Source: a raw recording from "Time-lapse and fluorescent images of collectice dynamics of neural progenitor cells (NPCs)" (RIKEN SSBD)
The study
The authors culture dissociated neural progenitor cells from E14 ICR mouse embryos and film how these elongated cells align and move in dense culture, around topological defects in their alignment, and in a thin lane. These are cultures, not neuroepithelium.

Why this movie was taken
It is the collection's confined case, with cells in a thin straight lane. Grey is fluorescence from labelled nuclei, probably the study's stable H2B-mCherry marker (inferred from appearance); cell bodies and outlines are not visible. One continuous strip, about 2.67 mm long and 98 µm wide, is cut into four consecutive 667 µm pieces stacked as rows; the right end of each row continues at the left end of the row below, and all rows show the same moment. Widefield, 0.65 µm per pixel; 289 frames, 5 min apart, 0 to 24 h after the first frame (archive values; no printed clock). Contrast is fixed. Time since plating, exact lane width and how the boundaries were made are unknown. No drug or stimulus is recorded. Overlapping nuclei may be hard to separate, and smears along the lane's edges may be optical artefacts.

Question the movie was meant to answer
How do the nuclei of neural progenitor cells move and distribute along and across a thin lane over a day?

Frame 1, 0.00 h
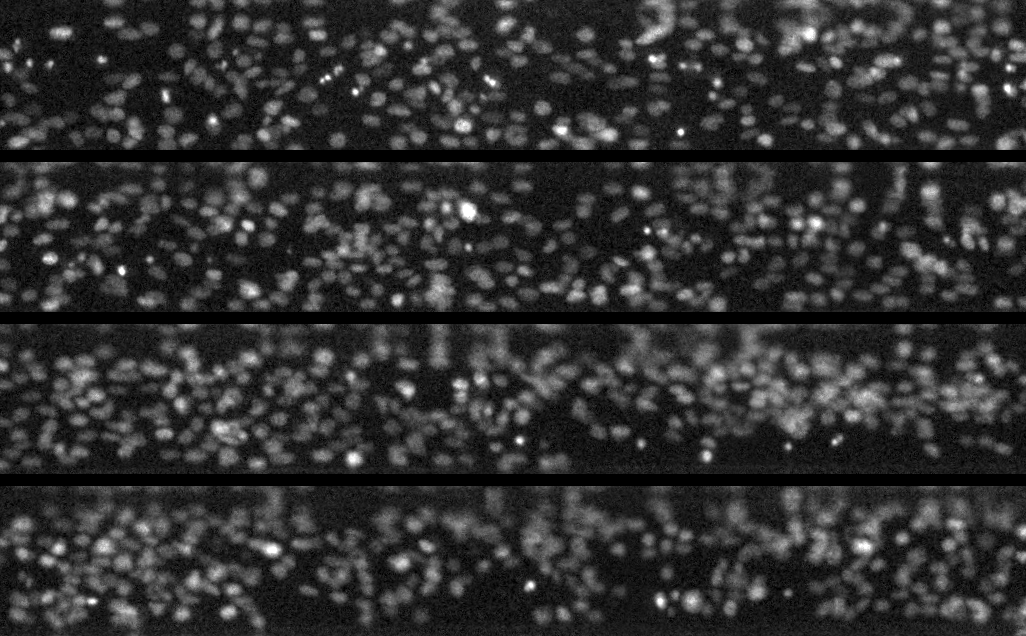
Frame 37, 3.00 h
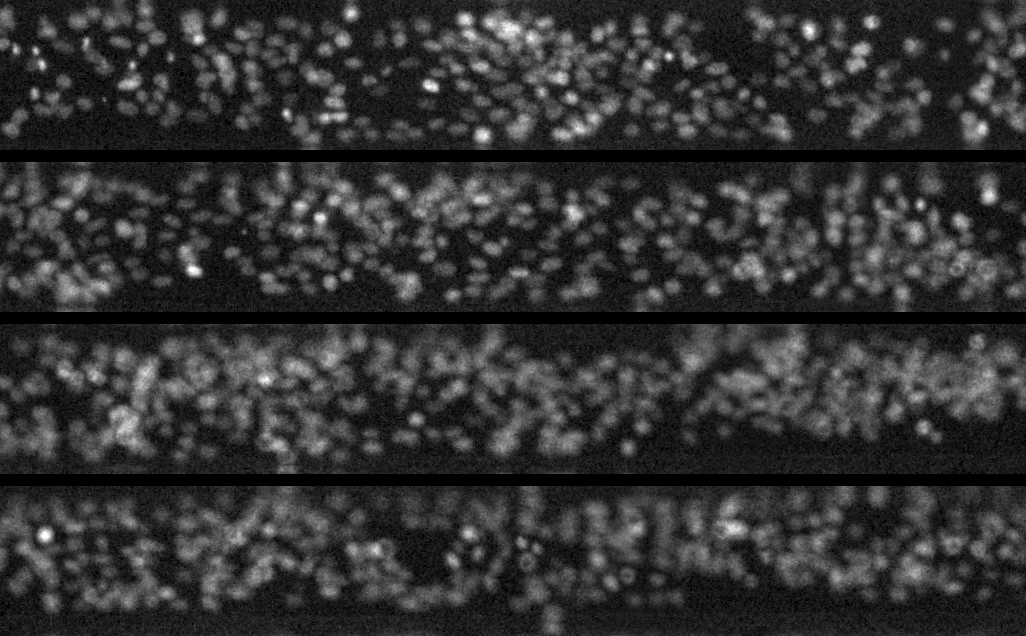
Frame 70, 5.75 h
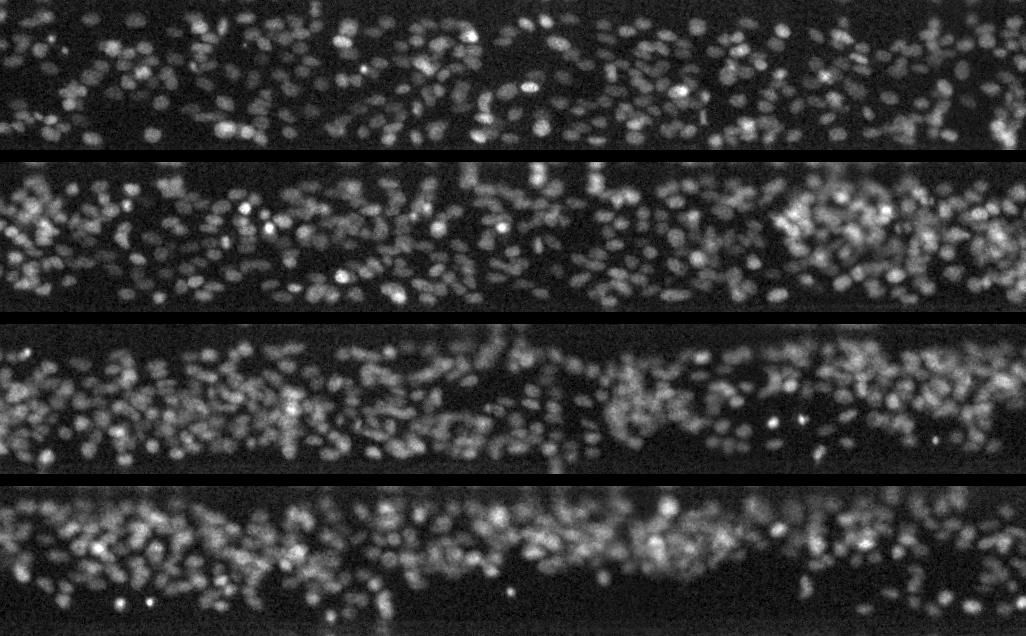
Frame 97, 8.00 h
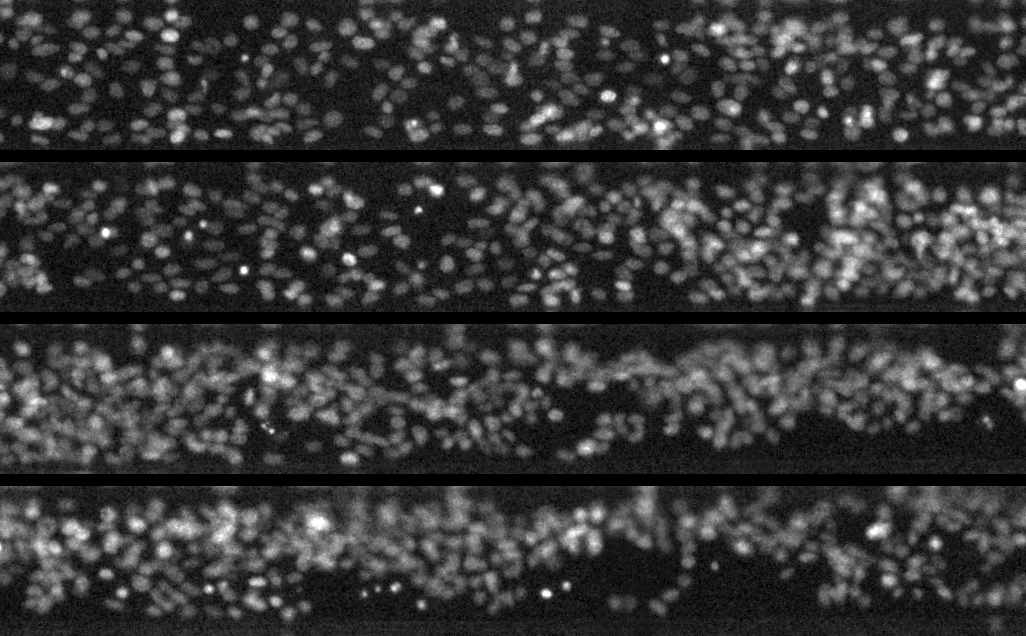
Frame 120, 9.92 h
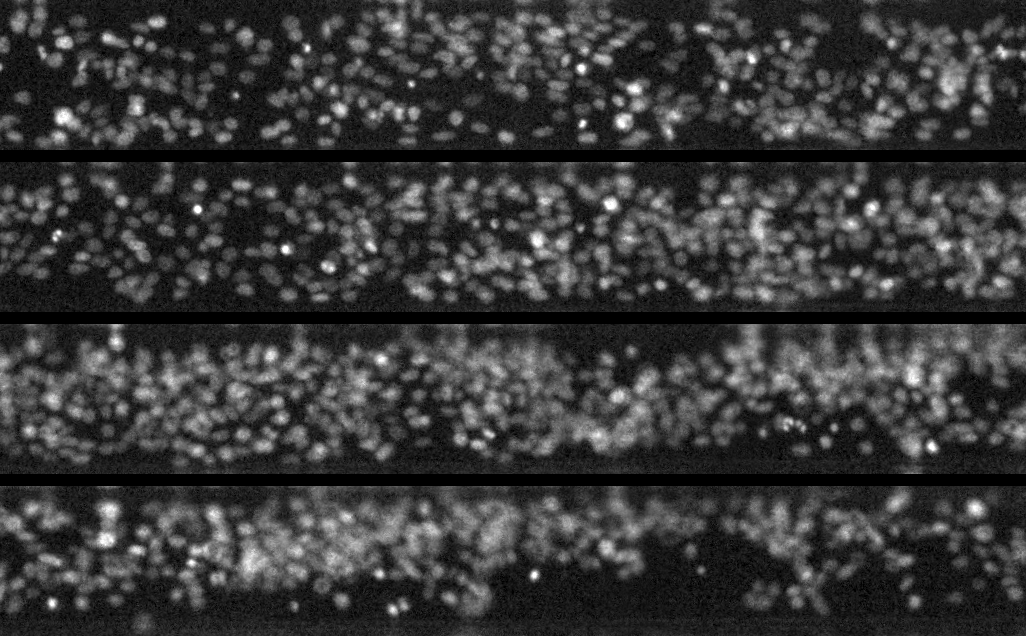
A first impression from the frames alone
Opposing wall streams share one handedness, then fade within about 8-10 h. Seen: early on, nuclei at the two walls move in opposite directions at roughly 1.2-1.6 µm/min, and in both streams the wall is on the right as displayed. By 8-10 h the stream toward the strip's end has largely lost its direction, while the other weakens more slowly. Established: a straight wall favours lengthwise movement but does not itself choose which way each wall runs; I recall published work on chirality-driven edge flow in neural progenitors, which should be checked. Inference: intrinsic cell handedness could set the sign, and crowding, adhesion or phototoxicity could switch the flow off. The unequal fading of the two walls may be newer than the flow itself. One lane with unconfirmed image orientation cannot separate handedness from chance sorting.

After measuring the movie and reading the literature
Opposing wall streams: one loses its direction
In one lane of crowded mouse neural progenitor cells, most fast cells along the two walls at first run in opposite directions, but one wall contains a long stretch dominated by the other direction, and the other wall loses its common direction at 6-7 hours as its cells become two-way and partly slower.

This is one lane. Replicate lanes, known image orientation and perturbations were not available, so neither cause nor mechanism is tested.

Nuclei beside the walls move quickly along them, and early on the two majorities oppose each other. At the bottom 57 of 94 tracks ran right and 7 left; at the top 32 of 67 ran left and 15 right (0-6 h). Correlation gives about 1.3 µm/min at each wall and a near-still centre, apart from a small leftward shift in the first 3 h. Medium flow would carry all nuclei one way, so this is cell motion.

Two parts of the first description need changing. First, handedness is only a majority. Between about 600 and 1300 µm the top wall ran mainly the other way for about 9 h: 18 right and 9 left of 35 tracks, against 2 right and 35 left of 47 elsewhere on that wall (3-10 h). It crosses a seam between displayed rows, so the layout did not create it. Because neighbours share direction, each wall offers only about six independent samples; the bias is suggestive (t = -2.2 and +2.6).

Second, the bottom stream loses its common direction at 6-7 h, within 1-2 h in all three thirds of the readable strip. By 7-10 h, 14 tracks ran right, 13 left and 33 were slow, of 60. So cells became two-way and partly slower; it is neither a clean stop nor a pure loss of direction. Two-sided velocity peaks last until about 19 h in the outermost layer and then flatten. The top wall kept a leftward majority late, 83 against 36 of 256 tracks (14-24 h).

Could processing have produced this? Layers were projected across 8-18 px, data pooled over blocks and hours, and widefield images merge overlapping nuclei. A 5 px vertical jump at 5 h was corrected without effect on the loss, and synthetic late streams were recovered. Late tracks are near the linking floor, so late speeds are uncertain.

Best reading: a weak sign bias, perhaps cell handedness, on self-organised domains. Achiral counterflow with chance sorting is almost as likely. Reversals could explain the forgetting, as these cells reverse about every 1-2 h (PMC11923915), but my reversal count was not decisive. Edge density shows no step; phototoxicity and crowding may add the slowing.

The nearest opened paper is PMC11923915; chirality-driven edge flow is already a title that could not be read. What may remain new is the counter-handed domain and the one-walled loss of direction, each seen once.

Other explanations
1. Achiral spontaneous counterflow with chance sorting of signs (about 40%). FOR: one lane, about 6 independent segments per wall, a counter-domain lasting about 9 h, no bottom bias later. AGAINST: both majorities match one handedness and the top keeps its sign late. Not excluded.
2. Slowing by phototoxicity or crowding as the main cause (about 10%, and a likely contributor). FOR: slow bottom tracks rise from 30/94 to 33/60, and mid-lane motion slows (fast share 0.40 to 0.18); PMC11923915 reports motility falling through phototoxicity; detected nuclei in x < 1.67 mm rise from about 820 to 1060. AGAINST as sole cause: left-moving bottom tracks increase from 7/94 to 13/60, which slowing alone cannot give; counts within 16 px of the bottom wall show no step (93-106 at 3-7 h), though crowded nuclei are undercounted; the top keeps its bias.
3. Measurement artefact for the bottom loss (about 5%): vertical jump, overlap, wrong links. AGAINST: unchanged across the jump after registration; synthetic streams recovered; three methods agree (correlation, 4-frame matching, tracks). Overlap still lowers late polarity by an unknown amount.
4. Medium flow or drift (under 3%). AGAINST: opposite velocities at the walls and a near-still centre; the small early leftward shift of the centre, about 0.07 µm/min, is far below wall speed.

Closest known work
Nearest paper opened: PMC11923915, ratchet flow of neural progenitors (passages). Same cell type and H2B-mCherry label, confined by PDMS walls. It reports reversals about every 1-2 h, directional flow decaying with time (attributed to reservoir size) and motility falling through phototoxicity. Differs: direction is set by ratchet shape; no straight-wall counterflow in the passages read.
Nearest by title, NOT opened: Yamauchi, Hayata, Uwamichi, Ozawa, Kawaguchi, 'Chirality-driven edge flow and non-Hermitian topology in active nematic cells', arXiv 2008.10852, and Yashunsky et al., 'Chiral edge current in nematic cell monolayers', PRX 2022; both seen as references in PMC13710842 (opened, passages). That the first uses neural progenitors is recalled, not checked.
NOT opened: PMC6071846, Duclos et al. 2018, 'Spontaneous shear flow in confined cellular nematics' (not in the open collection).
Opened, passages: PMC9120158, antiparallel endothelial streams on grooves without walls; no handedness found there.
Left as possibly new: the long counter-handed domain, and the loss of common direction at one wall but not the other. Whether the unopened papers show either is unknown.

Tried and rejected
- 'Direction lost, speed kept': my first reading, narrowed after tracking showed slow bottom tracks rising from 30/94 to 33/60 and lower fast speeds.
- 'The flow simply stops': rejected; left-moving bottom tracks increase and two-sided velocity peaks persist at 7-19 h.
- Reversals as the shown mechanism: not established, 16/94 against 17/60 tracks, with a scrambled background of 2/15 and 3/31.
- Fixed wall bands: replaced after the jump at frames 60-61; result unchanged.
- Edge density step as trigger: not found.
- Polarity ratios in the right half late in the movie: unusable, denominators near zero.
- fig4b.avi as a control: no wall, no nuclear label.

